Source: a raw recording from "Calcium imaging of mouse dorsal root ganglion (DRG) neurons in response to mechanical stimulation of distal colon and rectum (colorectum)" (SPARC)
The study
The authors remove mouse colorectum with its spinal nerves and dorsal root ganglia (DRGs) still attached, keep them in warm Krebs solution, stimulate the colorectum mechanically, then chemically, and image neurons in each ganglion to learn which respond and where they lie.

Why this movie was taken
It is one of many routine recordings across ganglia, mice and stimuli, not chosen for what it shows. It films the T13 DRG of a 15.7-week female (saline group; treatment not explained). VGLUT2 sensory neurons express GCaMP6f (brighter when calcium rises). The file name suggests graded colorectal distension (15 to 60 mmHg), but this is not certain; onset times are not recorded. Only a small share of the neurons serve the colon. Top: widefield fluorescence, reduced in size. Bottom: same field, aligned, each spot's rise over its baseline relative to its surroundings (black none, white 4%), lightly smoothed; it hides field-wide changes, and movement, focus shifts or debris can light it up; rings or crescents are probably dust. 175 frames, 0 to 34.8 s, one kept in 12, so brief events can be missed. Scale unknown; the record's frame rate and pixel size do not fit this file.

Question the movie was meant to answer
Do any neurons in this ganglion change calcium during the recording, and if so where and when?

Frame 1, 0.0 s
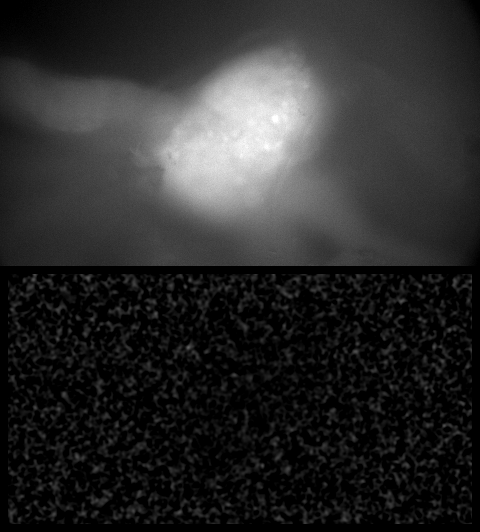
The T13 ganglion holds the cell bodies of sensory neurons whose single axon splits, one branch running out through the spinal nerve to the periphery and the other through the dorsal root toward the spinal cord. Here it is the bright oval swelling, with paler bundles, probably root and nerve, leaving at opposite ends. When the colon wall stretches, mechanically gated channels in colonic endings should depolarize them and fire action potentials. Spikes that reach the soma open voltage-gated calcium channels, and GCaMP6f brightens within a fraction of a second, then fades more slowly as calcium is pumped out or stored. The experiment, possibly graded distension, asks which somata do this. Few should, since most T13 neurons serve skin, muscle or other viscera.

For now the ganglion looks quiet. A handful of somata in its middle and toward its far end outshine their neighbours, but a single frame cannot separate high resting calcium from more GCaMP, shallower position or sharper focus. The change map shows only fine speckle, as common outside the ganglion as within it, and no soma-sized spot stands clearly above it. The speckle is weaker over the ganglion because brighter tissue gives relatively less noise, so it does not show lower neuronal activity.

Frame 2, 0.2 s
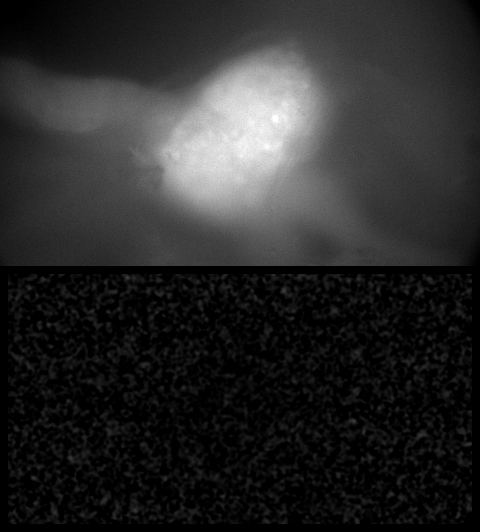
The ganglion stays quiet over this fifth of a second, and no neuron shows a calcium rise. The change map's speckle rearranges and weakens across the whole field, including where there are no cell bodies, so this is noise settling rather than neurons falling silent. A soma that had just fired should leave a compact spot persisting between frames, because calcium clears from these large cell bodies more slowly than it enters, and none does.

The same few somata outshine their neighbours, as steady differences in GCaMP content, depth or resting calcium would produce, though 0.2 s is too short to exclude a slowly decaying signal. Either colonic afferents here are not yet being driven, or any response is too small or too deep to detect; without a stimulus time, the frames cannot say which.

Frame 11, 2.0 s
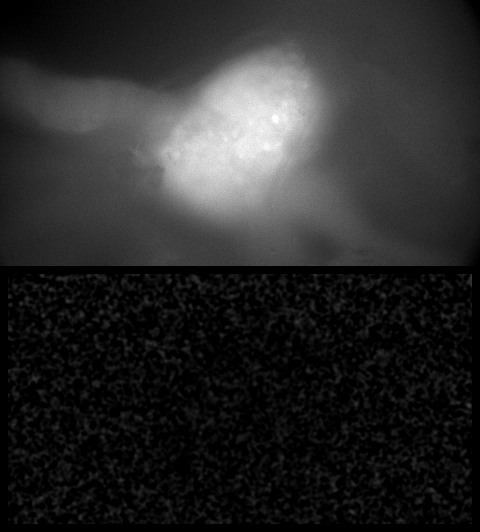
The ganglion remains at rest, with no neuron showing a detectable calcium rise over these 1.8 s. The change map's speckle reshuffles from frame to frame, inside and outside the ganglion, and no soma-sized spot holds its place as a firing neuron's calcium signal should.

The brightest somata, in the middle and toward the far end, have not visibly dimmed. This weakens the idea that they were caught in the decay of an earlier burst, since in other work on DRG somata GCaMP6f usually returns to baseline within 1 to 2 s (PMC6513768). Steady differences in GCaMP content, depth or resting calcium are likelier, although sustained firing could also hold a soma bright. The contrast between neighbouring somata stays within about 1%, so focus is steady and no group of cells brightens together.

This quiet stretch is a useful reference for any later response, but it does not show that colonic afferents are unresponsive, because stretch may not have begun.

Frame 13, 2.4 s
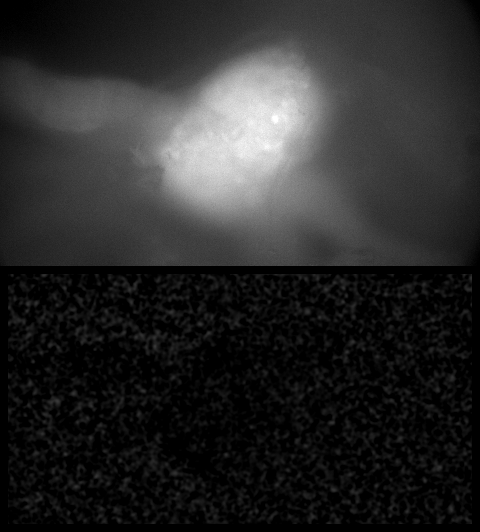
The ganglion's neurons still show no detectable calcium rise, as no soma-sized spot appears and holds its place over these 0.4 s. What changes is the light reaching them. The attached bundle dims by roughly 1% at 2.2 s, and by 2.4 s the dimming has spread over the near half of the ganglion, while the far end is much less affected.

A soft-edged dimming that travels from nerve to ganglion in a fifth of a second, covering many cells at once, is not how calcium leaves neurons. Each soma clears calcium on its own schedule, and a shared fall would need shared activity beforehand, which was not seen. Something out of focus, probably drifting in the bath, is shading the tissue. The speckle that gathers along the border while the interior goes dark is the same shadow seen relative to its surroundings, so it is neither activity in the bundle's axons nor a sign of stretch. For the moment the shading could hide a weak calcium rise in the near half.

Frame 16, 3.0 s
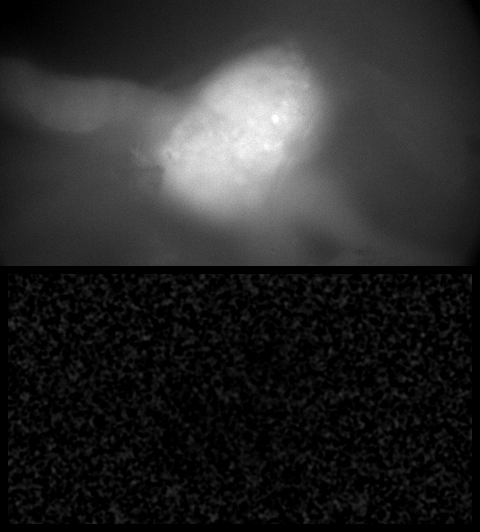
The ganglion's neurons stay at rest over this 0.6 s, with no lasting calcium rise in any soma. The shading that covered the near half at 2.4 s is still there at 2.6 s, has shrunk toward the flank away from the bundle by 2.8 s, and is gone by 3.0 s, when the cells are as bright as before. Full recovery within about 0.6 s, with a moving edge, confirms something passing through the light path rather than a change in calcium. It also argues against a lasting focus change or movement of the ganglion.

Faint specks at the ganglion's margin and near the bundle hold their places for two or three frames, but they are barely above the noise, too small for somata and as common away from cell bodies. Two frames of persistence is therefore not enough to identify a firing neuron. There is still no sign that colonic afferents are being driven.

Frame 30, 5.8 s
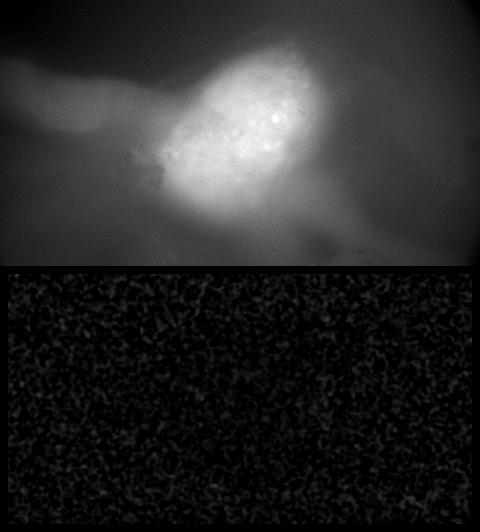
The ganglion's neurons remain at rest over these 2.8 s, with no soma showing a calcium rise that holds its place. The strongest specks at 5.8 s, including a loose group near the paler bundle and away from the cell bodies, have no counterpart at 5.4 s, so they read as noise.

The brightest somata have now kept their rank for almost six seconds, several times the usual decay of a brief GCaMP6f signal. That further favours steady differences in GCaMP content, depth or resting calcium. Steady firing is still possible, because the map shows only rises above each spot's own baseline and would hide it, but in other work most uninjured DRG neurons fire little without input. Colonic afferents here are probably not yet being driven strongly; one or two spikes in a deep soma could still raise calcium too little to see.

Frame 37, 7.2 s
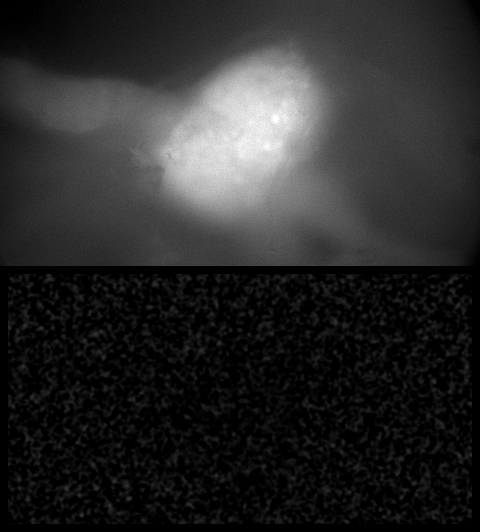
One neuron in the ganglion's far half begins to respond. Its calcium climbs from baseline at about 5.4 s to roughly 1% above it by 6.4 s and stays there to 7.2 s, while the change map shows a compact spot at the same place at 6.4, 6.6 and 6.8 s, fainter at 7.2 s. The spot is about as wide as the brightest soma nearby, which suits one cell body, and it lies between that soma and the far margin. A climb lasting about a second suggests several spikes adding calcium faster than pumps and stores remove it.

The rise is small. In other work one spike in a DRG soma usually lifts GCaMP6f by more than 3% (PMC6513768), so this cell is probably diluted by out-of-focus light or expresses little indicator. Tissue movement is an unlikely cause, because the ganglion shifts too little here and no sharp-edged neighbour changes with it.

The other somata stay quiet. Even if stretch has begun, few would be expected to respond, since mouse distal colon neurons are numerous in L6 and much scarcer in T13 to L1 (PMC11263295). The cell's target is unknown.

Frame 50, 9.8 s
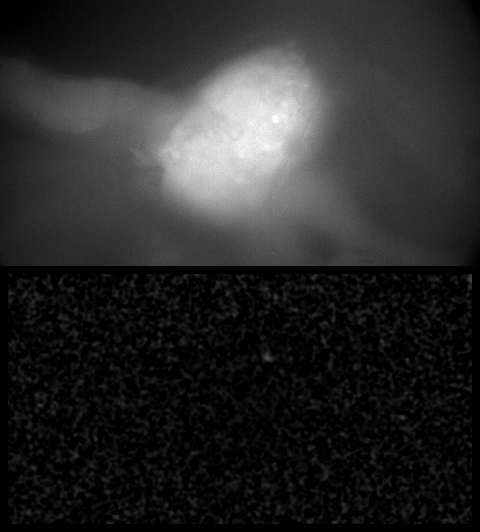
The far-half neuron keeps its calcium raised, at about 1% above baseline for these 2.6 s, and reaches its highest level, about 1.5%, at 9.6 to 9.8 s. Its spot flickers in the change map, clear at 7.6 to 8.4 s, faint at 9.0 s and strong again by 9.8 s, but the cell never returns to baseline. GCaMP6f in DRG somata usually recovers within 1 to 2 s of a spike (PMC6513768), so a plateau this long needs repeated firing, probably with a faster burst near 9.6 s. Individual spikes cannot be picked out of such a weak signal.

A small tissue shift could light a sharp-edged cell, but brightness changes too gently across this spot for the tiny shifts present to produce such a rise, and the much brighter soma nearby does not light up with it.

The rest of the ganglion stays quiet, as expected if few afferents are driven. Without a stimulus time this could be spontaneous firing as well as a response, and the neuron's target is unknown.

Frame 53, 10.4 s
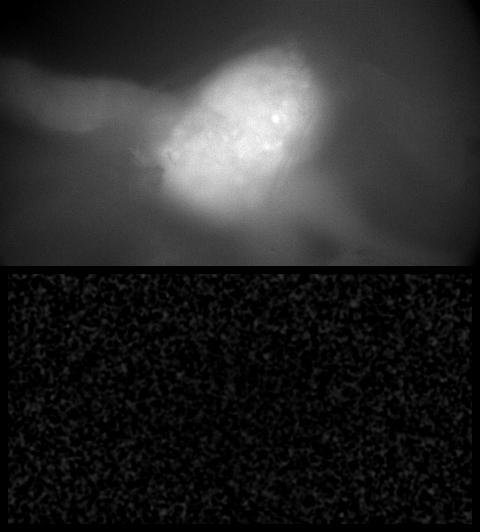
The far-half neuron's calcium eases from its peak but does not return to baseline. Its spot weakens through 10.0 and 10.2 s and is hard to tell from the speckle at 10.4 s, yet averaged over this second the cell is still about 1% brighter than before it began to respond. Firing probably slowed after the burst near 9.6 s, letting pumps and stores bring calcium back to the earlier plateau, while enough spikes continued to hold it there.

The single-frame map understates this, because a 1% rise in one soma is close to its noise. A change of focus would alter neighbouring somata too, and they hold steady. No other soma rises.

A raised level that has now lasted about 4 s is longer than a few isolated spikes would leave behind. It fits slow, continuing firing, either spontaneous or driven by a weak, maintained stimulus; the frames cannot say which.

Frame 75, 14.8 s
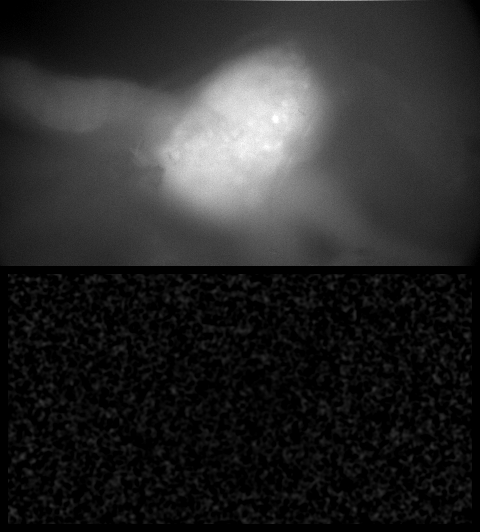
The far-half neuron recovers slowly rather than falling silent. Its excess brightness averages about 0.9% near 11 s and 0.6 to 0.8% from 12 to 14.8 s, and its spot shows again at 11.2 and 11.8 s in the same place. Since GCaMP6f in DRG somata usually recovers within 1 to 2 s (PMC6513768), calcium left over from a burst should be gone by now. Continued firing at a falling rate explains the long tail better, although slow calcium removal in this particular cell could contribute.

No other soma shows a calcium rise that lasts over these 4.4 s. A single weakly active cell amid quiet neighbours argues against strong drive to many of the somata in view. It could be one colonic afferent adapting to a maintained stretch, or a neuron firing spontaneously; without a stimulus time the two look the same.

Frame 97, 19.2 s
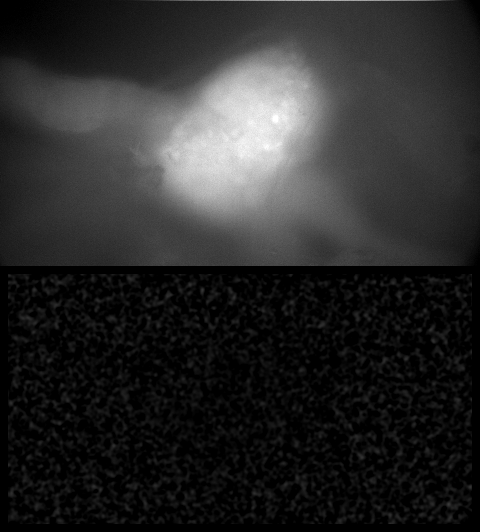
The far-half neuron's calcium continues to sink, from about 0.7% above baseline near 15 s to about 0.4% by 19 s, interrupted by a short rebound. At 17.0 to 17.2 s its spot returns clearly in the same place and is the strongest among the cell bodies, then fades by 17.8 s. A few extra spikes would do this in a cell whose firing is otherwise dying down.

This is now more than 13 s after the first rise, far longer than GCaMP6f needs to recover from one burst in such somata, so the neuron has probably been firing on and off throughout. The other somata show no rise that outlasts the noise, and the bright ones keep their level, which still points to steady differences in GCaMP content, depth or resting calcium.

Strong, maintained drive to many somata looks unlikely so far. Brief firing could still have fallen between the frames, and deep or weakly active cells could remain hidden.

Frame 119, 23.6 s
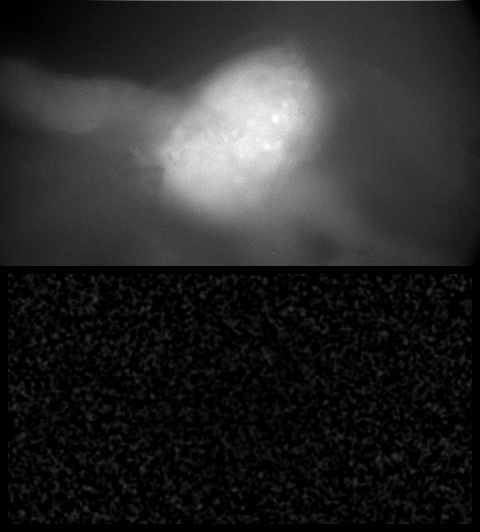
The far-half neuron reaches baseline and then begins to rise again. Its excess brightness falls from about 0.4% at 20 to 21 s to almost none by 22 s, so calcium has been cleared and firing has probably paused. From about 23.2 s it climbs once more, and at 23.6 s its spot is back in the same place, the strongest among the cell bodies. Repeated rises at one soma-sized site, separated by a return to baseline, are what a neuron firing in bouts would give, and a single tissue shift would not.

No other soma shows a clear rise over these 4.4 s. If pressure were climbing in steps through this period, neurons with higher thresholds should join those already firing, and that has not happened among the visible cells. Probably few colonic somata lie shallow enough to be seen here, or the stimulus has not reached an effective level, or this neuron's bouts are spontaneous; the frames cannot separate these.

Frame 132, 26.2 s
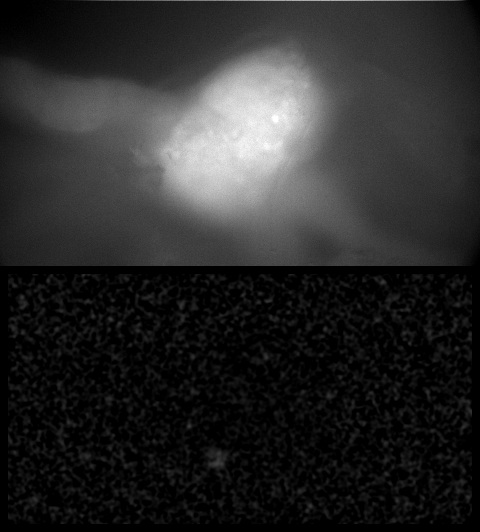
A second neuron, or a small group, probably begins to fire while the far-half neuron is still active. A patch over cell bodies in the ganglion's near half, toward the flank away from the brightest soma, starts to lift at about 25 s, is clear by 25.8 s and reaches about 1.2% by 26.2 s. A climb of more than a second suggests calcium building up over several spikes, because a single spike should peak sooner and then fade. The far-half neuron holds about 0.8% above baseline throughout, so the two signals overlap.

The patch is about three times as wide as the brightest soma. A soma well below focus would be blurred like this, and so would several neighbouring cells. The ganglion also slips slightly from about 25 s, by a few hundredths of a soma's width. That is too little to brighten this smooth region by 1%, but might reflect a pull from the colon or simple drift.

A speck about a third of a soma's width, toward the paler bundle, lights at 25.2 to 25.4 s. It looks too small for a cell body. Out-of-focus debris cannot be excluded for either near-half signal, and whether colonic stretch drives these cells is unknown.

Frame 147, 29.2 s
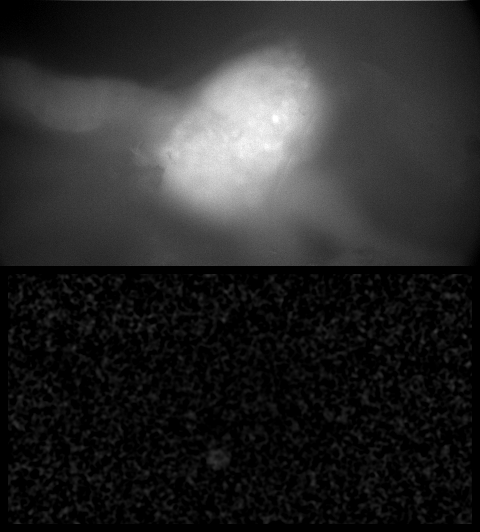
The near-half signal persists through these 3 s with a real dip and recovery, so its source probably keeps firing. The patch falls from about 1.2% to 0.7% by 27 s and climbs back to about 1% by 29 s. Slow clearance from a large soma could explain the persistence but not the second rise, which needs more calcium entry. The far-half neuron stays raised, at about 0.7 to 0.9%, until about 28.8 s and then drops sharply, so by 29.2 s its spot is gone. Its bout has ended while the near-half one continues, and they are not simply sharing one rhythm.

At 29.2 s the patch is rounder with a dimmer interior. GCaMP6f is largely excluded from the nucleus, so a soma can look like this, but so can out-of-focus dust. Staying put argues against drifting debris, not against debris that has settled.

The much smaller speck toward the paler bundle also holds its place. It looks too small for a soma and could be a particle or an edge that moved. No further soma clearly joins in, so there is no sign of broad recruitment by colonic stretch.

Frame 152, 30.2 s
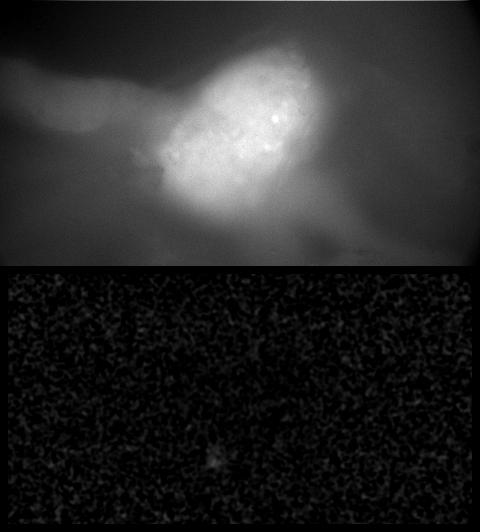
The near-half source's calcium probably stays raised, now about 5 s after it began to climb, which fits repeated firing better than one short burst, although slow clearance from a large soma could account for part of it. Its patch is present in every frame from 29.2 to 30.2 s at about 1% above baseline, with no clear decay and no further build-up, as when calcium entry roughly balances removal. The far-half neuron, meanwhile, has fallen to baseline, so its firing has stopped or slowed.

The near-half signal gathers toward one side from 29.6 s, and the dimmer interior is gone by 30.2 s. A nucleus would not vanish in a second, so that interior no longer supports a cytoplasmic ring and may have been noise. Because a soma also keeps its outline, the uneven shape could mean two neighbouring cells with different time courses, noise on a weak signal, or out-of-focus debris shifting slightly. The last possibility makes the neuronal reading less secure.

No other soma clearly joins, so activity is now confined to this patch.

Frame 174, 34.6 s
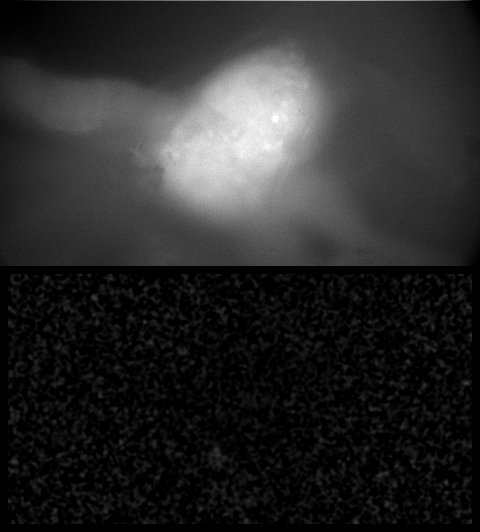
The near-half source's calcium sags but does not return to baseline. It slips from about 1% above baseline near 31 s to 0.8% by 32 s, dips to about 0.4% at 33.2 to 33.4 s, and is back to 0.7 to 0.9% from 33.8 s. Firing probably slows and then resumes, since the recovery needs fresh calcium entry.

The dip exceeds the noise, but it is brief for a large soma to clear and refill, so a short shading of the light path or debris moving slightly fits as well. The ganglion's slight slip since 25 s has mostly reversed by about 31 s, yet the patch remains, which further argues against tissue movement as its cause.

The far-half neuron stays near baseline apart from a weak flicker around 32.6 s. The small speck toward the bundle also persists, still too small for a soma. With the recording almost over, the ganglion has shown one neuron active in bouts and one broader, longer signal, and no wide recruitment as strong colonic stretch might produce.

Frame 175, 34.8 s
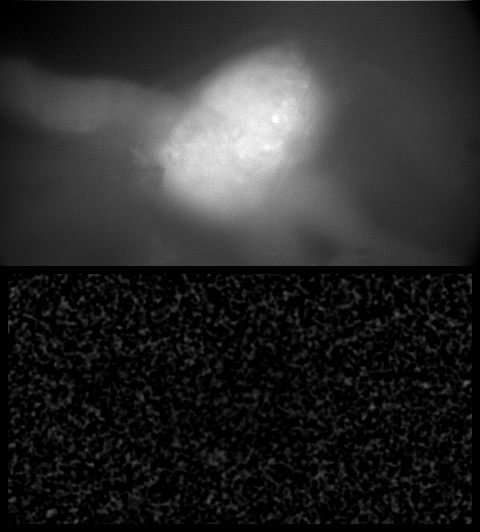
The near-half source is still active, or at least still loaded with calcium, as the recording ends. Its patch keeps about 0.8% above baseline, roughly two-thirds to three-quarters of its highest level, some 9 s after it began to climb. The patch looks fainter at 34.8 s because the speckle strengthens across the whole field in this last 0.2 s, including where there are no cell bodies, so neither reflects a change in firing. No other soma rises.

Over the recording, two sites show calcium rises well above the noise. A soma-sized one in the far half rose from about 5.4 s, peaked near 9.6 s, declined to baseline by about 22 s and rose again from about 23.2 to 28.8 s. A broader one in the near half rose from about 25 s and lasted to the end. The first is the better candidate for a single neuron because of its size and repeated bouts; the second could be a deep soma, several cells or, less likely, settled debris. Neither can be tied to colonic stretch without stimulus times, and the quiet of the rest says little about colonic afferents that are deep, weakly active or outside this view.

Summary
T13 sensory neurons carry signals from the body, including the colon, to the spinal cord. When endings fire, spikes can invade the soma and open calcium channels, and GCaMP6f brightens until pumps and stores remove the calcium. In this movie most somata showed no detectable rise for 34.8 s.

One soma-sized site in the far half rose from about 5.4 s, peaked at about 1.5% near 9.6 s, declined with a rebound at 17 s to baseline by about 22 s, and rose again from about 23.2 to 28.8 s. GCaMP6f in DRG somata usually recovers within 1 to 2 s (PMC6513768), so this neuron probably fired in long bouts. A broader patch in the near half began rising at about 25 s, reached about 1.2% by 26.2 s, fluctuated, and was still about 0.8% up at the end. Repeated firing would explain it; debris is possible but tissue movement is not enough. The two overlapped for about 4 s, and no broad recruitment appeared. A dimming that crossed the bundle and near half at 2.2 to 2.8 s was a passing shadow, not calcium.

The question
Yes, probably at two places. The far-half neuron changed calcium from about 5.4 to 22 s and again from 23.2 to 28.8 s: absent at 3.0 s, clear at 6.6 and 9.8 s, weak but present on averaging to 20 s, back by 23.8 s, gone by 29.2 s. The near-half patch is absent at 10.4 s, clear from 25.8 s and present at 34.8 s. Both are well above the variation of random spots in the ganglion, though only about 1%. Three other recordings of this ganglion support this: the far-half site is active in all of them, including two with fluid flow, and the near-half patch appears in the other probable distension recording, peaking near 25 s, but not clearly in the flow recordings. Without stimulus times or identified targets, neither can be called a colonic response, and silence elsewhere does not exclude deep, weak or brief activity.

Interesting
1. The far-half neuron's bouts recur in every recording of this ganglion checked, whatever the stimulus. It may fire spontaneously, or it may be an afferent sensitive to both stretch and flow, as muscular-mucosal afferents are in other work (PMC6513768). I am fairly confident it is a neuron, not of its cause. Recordings with no stimulus, and then with the nerve blocked, would separate the two.

2. The near-half patch is about three times as wide as the brightest soma and became lopsided from 29.6 s. One deep soma, two or more neighbouring neurons, or debris could produce this. Its recurrence in the other distension recording, but not clearly under flow, hints at a stretch-driven afferent; confidence is low. Coupling between neighbours through satellite glia is less likely in a young mouse, where dye coupling between neurons and glia was absent (PMC9916822). Confocal or two-photon imaging with timed distensions would count the cells and test the link.

3. The brightest somata stayed bright without visible rises. They could have more GCaMP, lie shallower or hold higher resting calcium; steady firing is less likely. I am fairly sure the brightness is stable, but not why. A ratiometric or lifetime calcium indicator would measure resting calcium, and blocking sodium channels would reveal steady firing.

